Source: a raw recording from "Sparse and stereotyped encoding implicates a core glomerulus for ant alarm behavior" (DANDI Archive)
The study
The authors image the antennal lobe, the brain's first smell centre, in living clonal raider ants (Ooceraea biroi) given alarm pheromones, general odorants or paraffin oil (negative control). They ask how alarm pheromones are represented across glomeruli and how alike this is between individuals.

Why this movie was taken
It is one of many recordings across odours and ants, not chosen for what it shows, and may be uneventful. A worker 92-99 days into adulthood expresses GCaMP6s in olfactory sensory neurons; a glomerulus brightens as calcium rises in their axons. 12% 6-methyl-5-hepten-2-one is given from 2.3 to 7.3 s. Right antennal lobe; nominally up is lateral, right anterior, but the picture may be rotated or mirrored. Left: fluorescence, dim planes brightened. Right: largest dF/F among planes against the first two volumes, black 0% or less, white +150%; falls are not shown, and movement or depth drift can cause speckle, patches or bright edges. Two-photon, 40 volumes at 0.83 per second, 0 to 47.18 s; 0.385 µm pixels. Maximum projection of 8 planes, 15 µm apart (35-140 µm deep), so depth is lost. Sideways shifts corrected; bleaching and depth drift not.

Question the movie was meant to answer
Does calcium in the antennal lobe change around this odour, and if so where and when?

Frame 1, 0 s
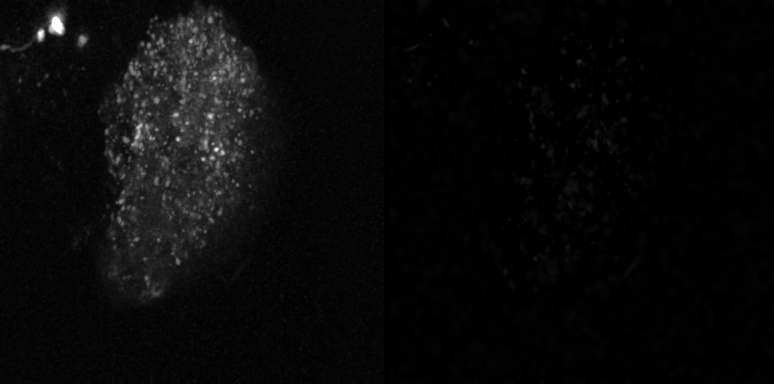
The antennal lobe is imaged before odour reaches the antenna. Olfactory sensory neurons have their cell bodies in the antenna and send axons into this lobe. In insects generally, axons from neurons sharing a receptor converge on the same glomerulus, where they synapse onto projection neurons and local interneurons; clonal raider ants have roughly 500 glomeruli (PMC11265976). GCaMP6s sits only in the sensory axons, so it reports the lobe's input: spikes open voltage-gated calcium channels in the terminals, and calcium brightens the sensor. It does not show what the projection neurons pass on.

The axons fill an elongated, sharply bounded neuropil with dim fluorescence and many small bright puncta, probably swollen terminals or sensor accumulations rather than whole glomeruli. The very bright bodies with a thin process outside the lobe are of uncertain identity and need not be active. The dF/F map is nearly dark, with faint scattered flecks and no coherent glomerulus-sized patch, as it should be because this volume is part of the baseline; ongoing resting firing would therefore be hidden.

From 2.3 s, 6-methyl-5-hepten-2-one will test whether few or many glomeruli receive input, and how long it lasts. This volatile ketone is an alarm pheromone of some other ants (PMC6153775); the blend identified from this species' own heads is 4-methyl-3-heptanone and 4-methyl-3-heptanol (PMC9941220).

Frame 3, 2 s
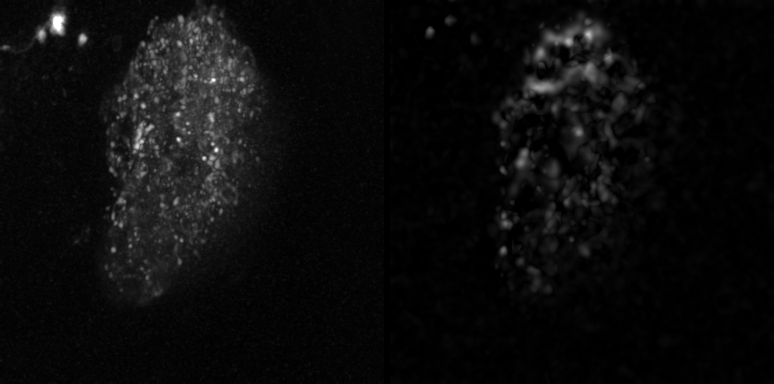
The lobe shows its first departure from baseline as the odour is due. With volumes about 1.2 s apart, this one falls at about 2.4 s, just after the 2.3 s command. Smooth bands and patches of raised dF/F appear at the nominally lateral end, with weaker mottling through most of the neuropil. The smooth patches could be calcium entering sensory terminals as the first ketone molecules open receptor channels on the antenna and spikes reach the lobe.

Movement is at least as likely, however. The lobe has not obviously brightened in the raw fluorescence, its pattern of puncta has changed, and the bodies outside it also light up, as expected if the brain shifted in depth. Perhaps the ant moved, spontaneously or on sensing the stimulus. The previous volumes' darkness is also weak evidence of quiet, since both define the baseline. Real input should persist in the same glomerulus-sized places; a movement artefact should vanish or rearrange.

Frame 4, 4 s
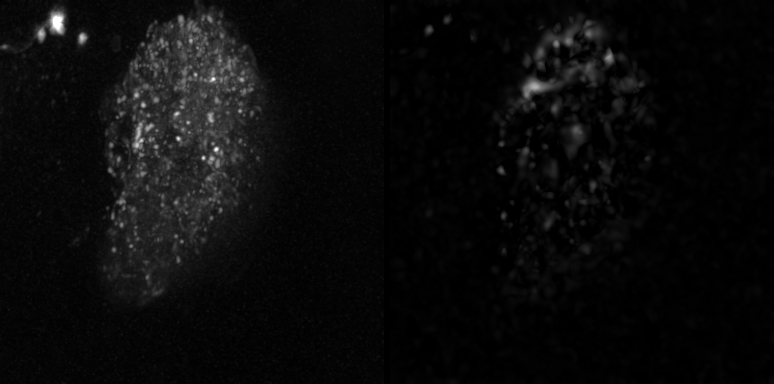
About 1.3 s into the commanded odour pulse, much of the earlier widespread signal fades while one site in the lobe begins to look more like sensory input. Averaged over the lobe, dF/F falls by about 40%, but the nominally posterior end of the band near the lateral end holds and brightens slightly, and the same place brightens in the raw fluorescence. Local persistence fits calcium starting to build up in the axon terminals of a few receptor types as their neurons fire, with GCaMP6s adding its own slow rise.

The general fading supports the earlier suspicion that much of the signal came from movement. Movement has not been excluded at this site either: the bodies outside the lobe remain faintly lit, and a sustained depth offset could also keep a band bright. Its gain since the last volume is too small to decide.

A smooth mid-lobe patch of plausible glomerular size now shows around the small spot seen before, but it is no brighter than it was, so it is not yet evidence of input.

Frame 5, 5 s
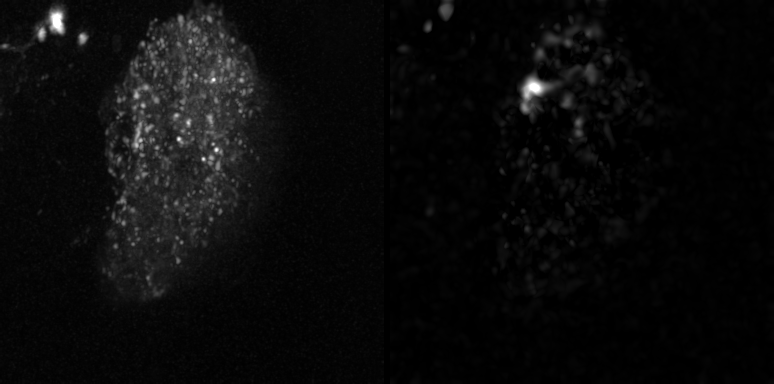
Sensory input now appears concentrated in one small region near the lobe's posterior margin, toward the lateral end. About 2.5 s into the commanded pulse, the site that was holding while its surroundings faded reaches the +150% display ceiling, as the rest of its band dims and a smaller patch just medial to it brightens. Growth at one fixed place fits axons of one or a few receptor types firing through the pulse, with calcium entry outpacing clearance and GCaMP6s still rising. The medial patch could be a neighbouring glomerulus or part of the same one.

The raw fluorescence shows a matching flare: this site is about two-thirds brighter than before odour, although the lobe as a whole has scarcely changed. Movement persists, since the bodies outside the lobe brighten in the map, but drift alone would less readily explain growth that is so focal, and that continues while the mottling elsewhere weakens.

The mid-lobe site is less convincing. Its smooth patch has broken into two small spots, more like shifting puncta.

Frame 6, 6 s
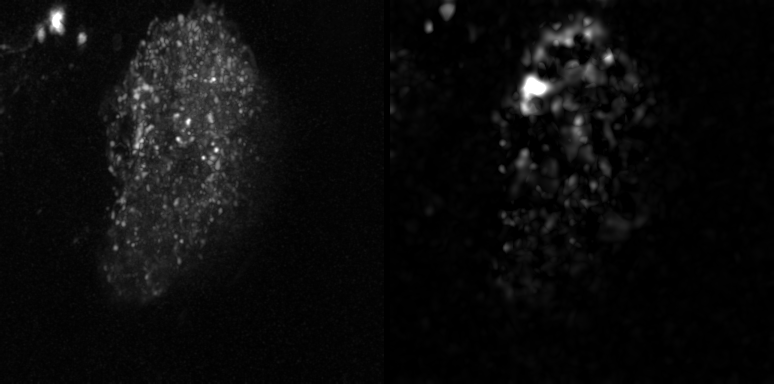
Sensory input to the small region at the posterior margin is still strengthening about 3.7 s into the commanded pulse. The area above the +150% ceiling has spread to the size of the whole earlier patch, and the patch just medial to it has brightened and now joins it, curving around a dark core. Calcium is probably still accumulating in terminals that keep firing, with GCaMP6s lagging behind. The wider saturated area need not mean newly recruited receptor types, since the edges of an active glomerulus cross the ceiling as it brightens. The dark core could be an unresponsive neighbour or tissue whose signal fell.

The weaker signals returning across the lobe and at its lateral tip are less convincing. They are mostly speckled, the raw puncta have changed again, and the bodies outside the lobe remain lit, so the brain has probably shifted in depth once more. Weak input to other glomeruli could be hidden in this mottling.

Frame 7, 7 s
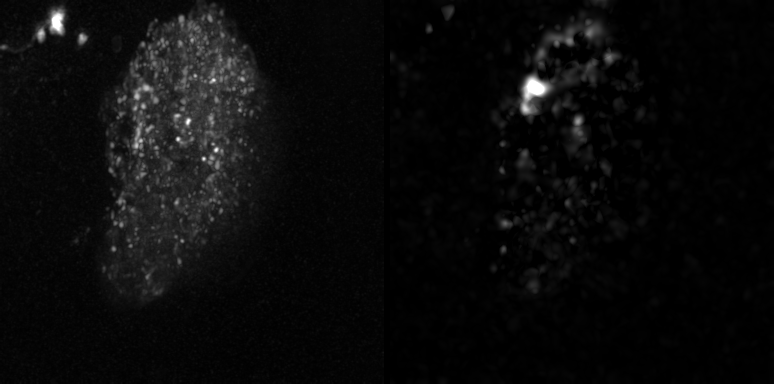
Sensory input to the small region at the posterior margin holds up to the end of the commanded pulse, about 4.9 s after its start, but has stopped growing. The area above the +150% ceiling keeps its place and is about a third smaller, while the patch just medial to it stays bright. Calcium entry and clearance in these terminals may be near balance, perhaps with some receptor adaptation, though the ceiling hides the true peak.

The contrast with its surroundings is informative. The mottling across the lobe falls by about 40% and the bodies outside it dim, yet this region loses well under a tenth of its mean signal and stays about twice as bright in raw fluorescence as before odour. At 2 s, when the lateral tip was lit even more strongly by apparent movement, the same place rose only about 50%. That makes movement a poor explanation for most of the signal and favours odour-driven calcium. The puncta have not regained their pre-odour pattern, however, so the brain is probably still displaced in depth and some movement contribution remains.

The mid-lobe spot also survives, with a faint patch medial to it, so I may have discounted it too far; it could be weaker input or a displaced punctum. The faint band at the lateral end remains ambiguous.

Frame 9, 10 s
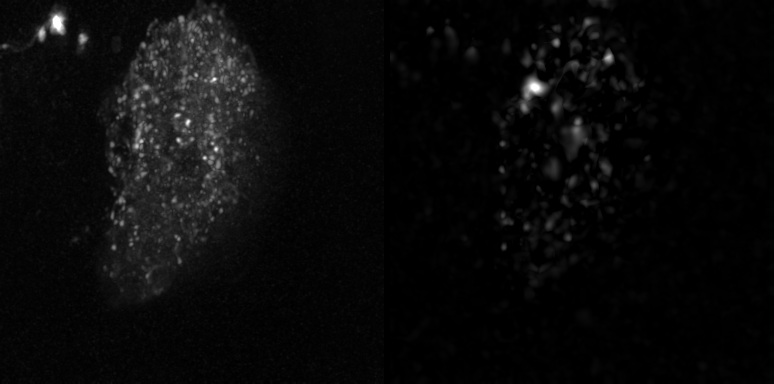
Sensory input at the posterior margin may be starting to wane, but movement blurs the moment. The strong site is as bright about 1.1 s after the commanded odour end as it was during the pulse, so firing or calcium outlasts the command. By about 2.3 s only a small core remains above the +150% ceiling, the site's mean has fallen by about a third and the patch just medial to it by nearly half. The axons may have reduced firing as the ketone clears, so that pumps and exchangers lower terminal calcium; residual odour and slow GCaMP6s decay could explain the lag.

That drop comes in a single volume, however, the same one in which the lateral band and tip lose most of their signal and the bodies outside the lobe go nearly dark. Part of the fall is therefore probably a depth shift rather than calcium clearance. What remains stands out far more clearly from the rest of the lobe than anything else does, which still supports an odour response.

The lateral band was probably mostly movement. The mid-lobe site broadens into a smooth patch that persists as the band fades. This could be weaker, slower input to another glomerulus, but its growth after odour offset and the changing speckle leave depth drift possible.

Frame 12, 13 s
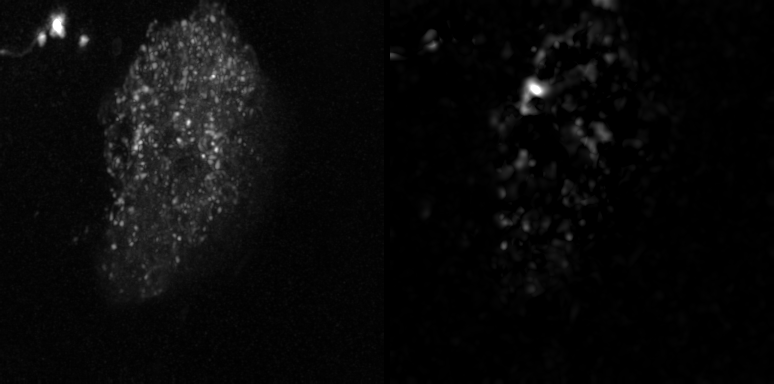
The sensory axons at the posterior margin have not returned to rest; the decline I described has stalled. About 6 s after the commanded odour end, a core above the +150% ceiling remains in the same place. It is slightly larger over the last two volumes than the two before, and the medial arm again curves around a dark core. Slow GCaMP6s decay alone should have dimmed this site steadily, so lingering ketone or continued firing after odour offset may be sustaining terminal calcium.

A depth shift could also contribute to the partial recovery: speckle rearranges over the same volumes, and the bodies outside the lobe show again in the last one. Drift is less likely to have created so fixed a focus, but it could be distorting the decay.

The smooth mid-lobe patch holds for two more volumes, then fades as irregular patches appear anterior to it. That could be weak input ending, but the rearrangement makes movement at least as plausible.

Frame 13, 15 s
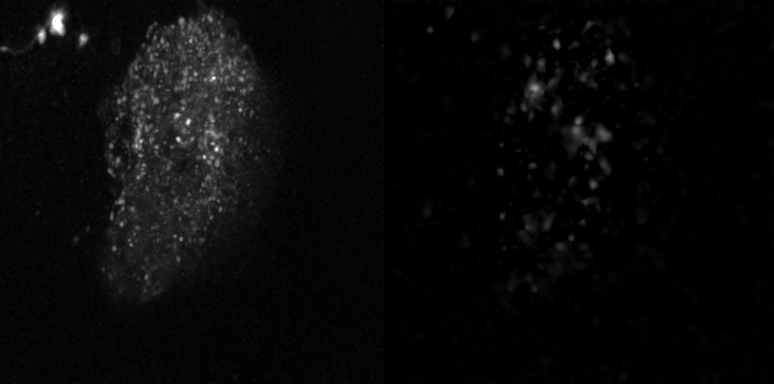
The strong response at the posterior margin drops sharply, ending the stall I described. About 7 s after the commanded odour end, no part of the site remains above the +150% ceiling; a dimmer focus is left in the same place, and the medial arm has broken into faint spots. If sensory firing has finally stopped, calcium extrusion and GCaMP6s decay could produce a fall this fast.

A depth shift probably contributes, though. The site changes shape as well as strength, with faint signal now where the dark core was, the raw puncta rearrange across the lobe, and the lateral tip loses about half of its remaining signal. With planes 15 µm apart, a small glomerulus could slip partly between them, so this drop alone cannot time the end of input.

The smooth mid-lobe patch returns beside the irregular patches anterior to it, which persist. Its fixed position fits weak, lasting input, but bright puncta appear there in the raw image too, so movement remains plausible.

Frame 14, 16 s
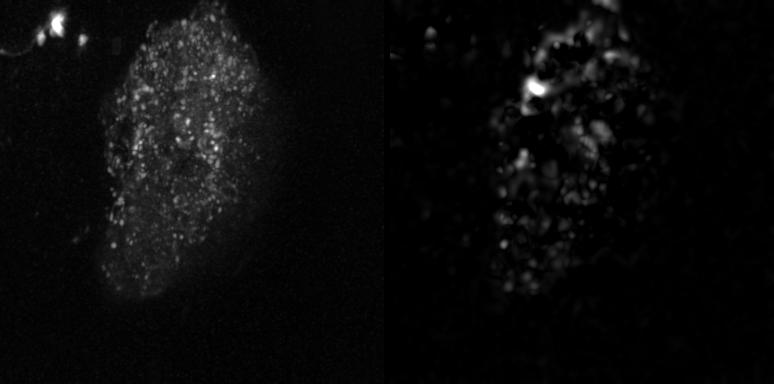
The sensory axons at the posterior margin light up again above the +150% ceiling, one volume after their sharp drop and about 8 s after the commanded odour end. The same place recovers its shape, with the medial arm again curving around a dark core. My suggestion that firing had stopped now looks weak: the 15 s drop was more likely the site slipping between planes. A fresh burst of firing could also raise calcium this fast, but the lateral band and the mottling return with it and the raw puncta rearrange, pointing to a depth shift.

Terminal calcium is therefore probably still high, from lingering ketone, continued firing or slow clearance. Movement alone would not give a signal this strong: at 2 s, when the lateral band and tip were brighter than now, this place reached less than half of its present level and the arm was faint. It remains nearly twice as bright in raw fluorescence, relative to the lobe, as before odour. Movement still changes how much of it is in plane, so the level is only approximate.

The mid-lobe patches keep their place, the anterior one now rounded and glomerulus-sized, consistent with weak lasting input. A spot near the posterior margin, farther medial, returns; it also showed at 2 and 6 s amid widespread speckle, so it is probably movement.

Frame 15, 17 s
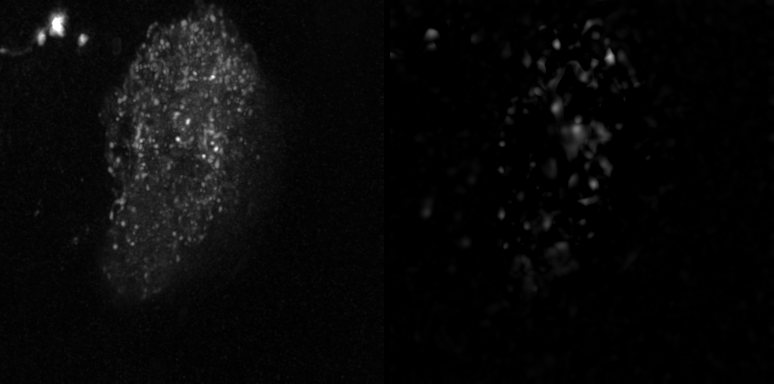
The sensory axons at the posterior margin lose nearly all their signal within one volume, about 10 s after the commanded odour end, but calcium clearance is probably not the main cause. The site goes from above the +150% ceiling to almost nothing in 1.2 s, whereas GCaMP6s decay alone would be expected to leave a clear remnant. The lateral band collapses too, the puncta rearrange, and the bodies outside the lobe remain faintly lit. This second abrupt loss, after a full recovery between, best fits the brain moving between two depths, with this site falling partly between planes in one of them. Terminal calcium there is therefore unknown, rather than shown to be at rest.

The mid-lobe patch broadens and brightens slightly as its anterior neighbour dims and breaks up. Its persistence allows weak lasting input, but bright puncta have appeared there in the raw image, so movement may explain this too. The spot farther medial on the posterior margin vanishes with the band, as expected of movement.

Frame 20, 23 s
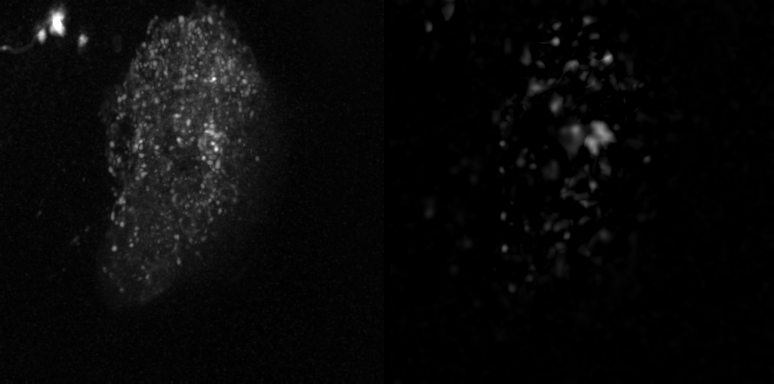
The sensory axons at the posterior margin may still hold raised calcium 13 to 15 s after the commanded odour end, but their signal comes and goes too abruptly to time it. A small spot shows briefly, nearly disappears, returns as a bright focus with an anterior extension for two volumes, then fades to a weak remnant. These returns support my view that the 17 s loss was not simply calcium clearance. Yet the focus now returns while the bodies outside the lobe are nearly dark, so my picture of two depths was too simple; irregular drift or intermittent firing could each contribute.

The mid-lobe patch holds steady, while its anterior neighbour recovers over several volumes and becomes the brighter of the two. Calcium could be rising in a second glomerulus, but so late a rise is unlikely to be direct ketone input. Bright puncta cluster there in the raw image, so slow depth drift is at least as likely.

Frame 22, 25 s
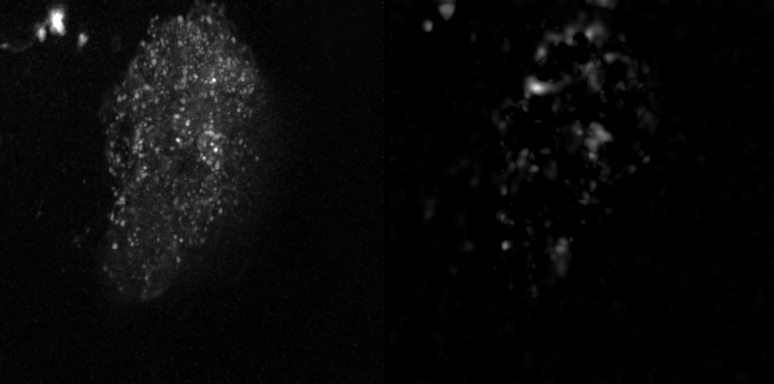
The sensory axons at the posterior margin regain signal over two volumes, about 18 s after the commanded odour end, while the mid-lobe patches weaken. The focus brightens at 24 s and again at 25 s, in the place where the earlier response was strongest, but it has lost the odour response's shape. The medial arm that curved around the dark core stays dim, and what returns is an elongated bar with an anterior extension, like the band at 2 s. At 25 s the site is only about half as bright as at 16 s. Most of the odour-evoked calcium has probably been cleared, though a small remnant is possible.

A depth shift explains the return best. The lateral band and the bodies outside the lobe brighten with the site in the last volume, just as the mid-lobe patch nearly disappears and its anterior neighbour dims. One movement could bring some structures into a plane and take others out. The mid-lobe pair held steady until that volume, so their abrupt dimming weakens my suggestion of a slow calcium rise in a second glomerulus, though weak input is not excluded.

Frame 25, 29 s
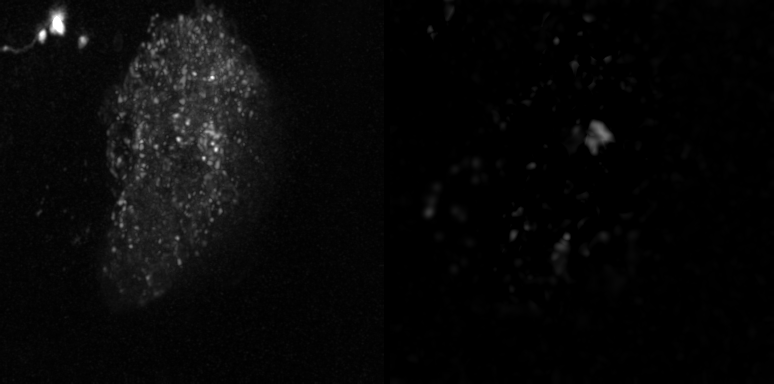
The sensory axons at the posterior margin have probably returned close to resting calcium by about 22 s after the commanded odour end. Their focus stays bright at 27 s, then vanishes in one volume amid widespread mottling, a loss too abrupt for calcium clearance and better explained by movement. By 29 s, however, the mottling, the lateral band and the bodies outside the lobe have nearly all gone dark, leaving the map quieter than at any time since the baseline, and the raw puncta resemble their pre-odour pattern more closely again. The brain has probably moved back near its baseline depth, and there this site shows almost no rise. When calcium fell is still unknown, and falls below baseline are hidden.

The anterior mid-lobe patch keeps its place and shape through both changes and now stands nearly alone, so I gave its dimming at 25 s too much weight. Sustained calcium in one glomerulus is plausible, but its late appearance argues against direct ketone input, and the bright puncta there leave local displacement possible.

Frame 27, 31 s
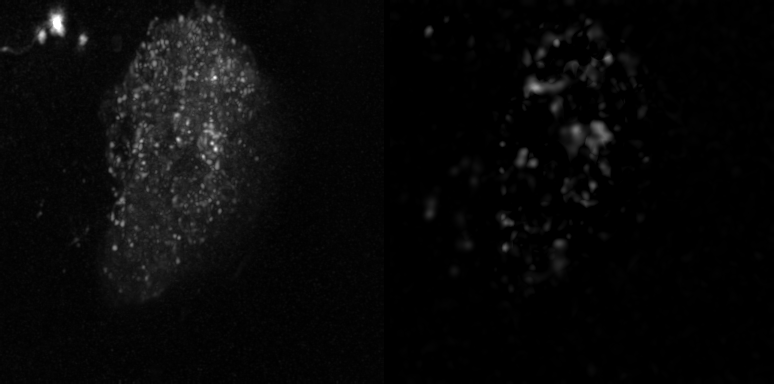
The sensory axons at the posterior margin show signal again about 23 to 24 s after the commanded odour end, but probably not because calcium has risen. A faint bar returns at the site at 30 s, then brightens into a focus with its anterior extension, still below the +150% ceiling. The medial arm of the odour response does not come back with it, so the bar looks like the movement band of 2 s rather than the pattern during odour. A small calcium remnant, or renewed firing, cannot be excluded; the ketone pulse is too distant to be its direct cause.

Movement probably accounts for most of the return: speckle spreads across the lobe over the same volumes and the raw puncta rearrange. The mid-lobe patch also reappears within one volume, beside its anterior neighbour, which holds its place and dims slightly. The bodies outside the lobe show only a faint spot, so their darkness is an unreliable sign that the lobe has returned to baseline depth.

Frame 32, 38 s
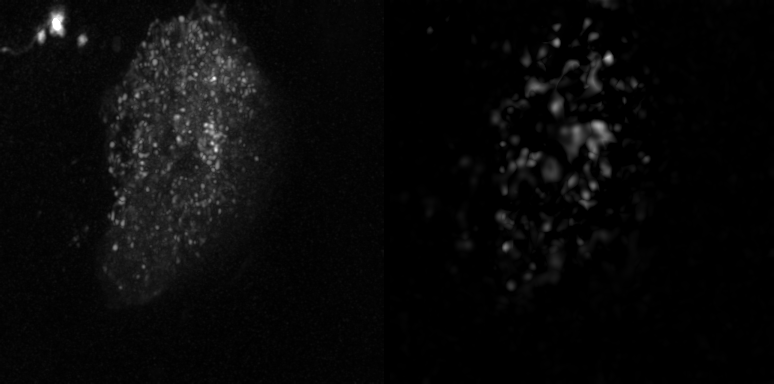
The sensory axons at the posterior margin probably show no new odour response 26 to 31 s after the commanded odour end; their signal mostly follows the lobe's movement. The focus dims at 34 s, brightens at 35 s as the lateral band returns, holds at 36 s, and is weak by 38 s as that band breaks up. The mid-lobe patch does the opposite, fading at 35 to 36 s and recovering at 38 s. The same trade-off occurred at 25 s, so alternation between depths explains part of the movement better than I allowed at 23 s, with irregular drift added. Reciprocal inhibition between glomeruli is conceivable, but would not explain the matching speckle changes.

Only the anterior mid-lobe patch stays bright through both states. Its terminals may hold raised calcium, unlikely to be direct ketone input this late, or slow drift may have displaced bright puncta there. A smooth oval patch medial to this pair, clearest at 38 s, is absent at 35 s, so it is probably also depth-dependent.

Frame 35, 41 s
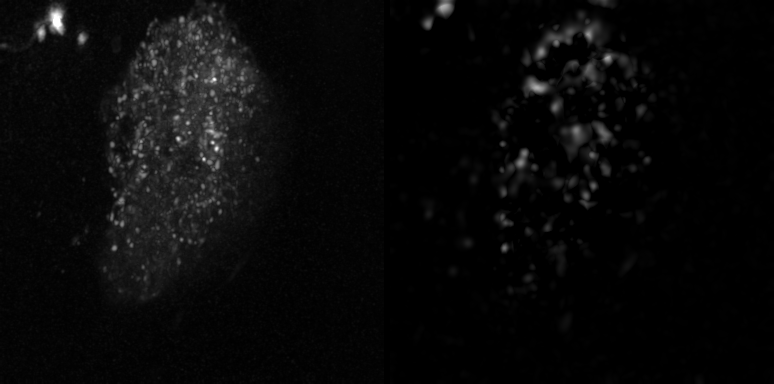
The sensory axons at the posterior margin show no convincing new response 31 to 34 s after the commanded odour end. Their focus brightens at 39 s, dims at 40 s and brightens again at 41 s, each time together with the lateral band. Such volume-by-volume reversal across separate structures fits the brain moving between two depths, perhaps through body or muscle movement too fast to follow at one volume every 1.2 s. Intermittent firing of several receptor types together is possible but less likely. A spot farther medial along the posterior margin flares at 39 s and falls back, so it is not clear input either.

The mid-lobe patch now holds through all four volumes, while its anterior neighbour weakens slightly when the band is present. The trade-off I described at 38 s is therefore inconsistent. Both sites could hold raised calcium, but lasting drift of bright puncta remains plausible, and the medial oval patch has faded. The bodies outside stay lit at 40 s without the band, so they are only a rough guide to lobe movement.

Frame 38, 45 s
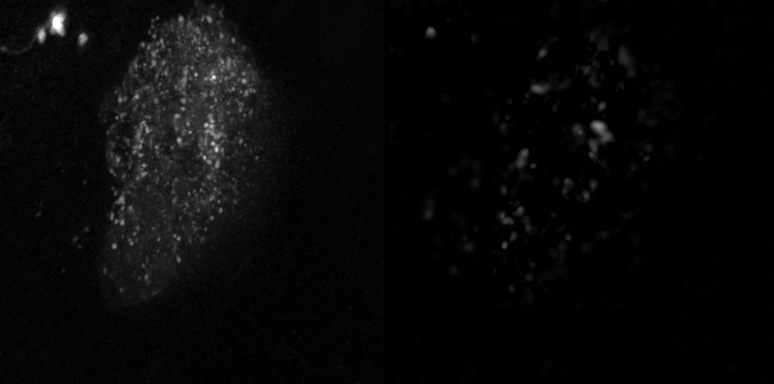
The sensory axons at the posterior margin still show no convincing new input, and by 45 s, about 38 s after the commanded odour end, their signal is weak. Their focus dims by about a third at 42 s, brightens at 44 s with the lateral band, then falls within one volume as the band and most of the mottling fade. At 44 s it is again a curved bar running anteriorly; the arm that lay medial to it during odour stays dark. A loss shared so widely fits the brain moving back toward its baseline depth better than many receptor types falling silent together, and the raw puncta look more like their pre-odour pattern at 45 s. A faint focus remains, so slightly raised calcium is possible, but drift could leave the same trace.

The mid-lobe patch holds at 42 s, fades as the band strengthens at 44 s, and stays dim when the band goes, which argues against simple reciprocal inhibition. Its anterior neighbour again outlasts the quieting, as at 29 s. Lasting calcium there or displaced puncta remain possible; its late onset still argues against direct ketone input.

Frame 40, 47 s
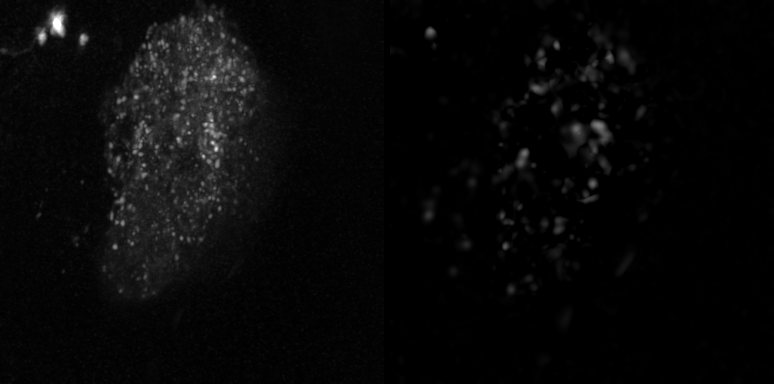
The sensory axons show no convincing new input 39 to 40 s after the commanded odour end, as the recording closes. The posterior-margin focus fades into irregular speckle at 46 s and returns weakly at 47 s, while the mid-lobe patch does the reverse, swelling and then dimming. The medial oval patch shows only at 46 s, when mottling spreads across the lobe. This again fits a brief depth shift better than several receptor types firing in turn. The anterior mid-lobe patch dims and recovers in place, so lasting calcium and displaced puncta both remain possible there.

Overall, the best-supported response is input from one or a few receptor types to the small posterior-margin region. It grew from 5 s, about doubled in raw fluorescence by 6 s, held to 8 s, and was still well above what movement alone gave at 16 s. Its medial arm had gone by 24 s and did not return when later depth shifts brought back a bar at the same site, so calcium had probably fallen close to rest. Its true peak is hidden by the display ceiling, and the exact time of its return by movement. Weaker input to other glomeruli could have been missed, and one trial cannot show that the response is specific to the ketone.

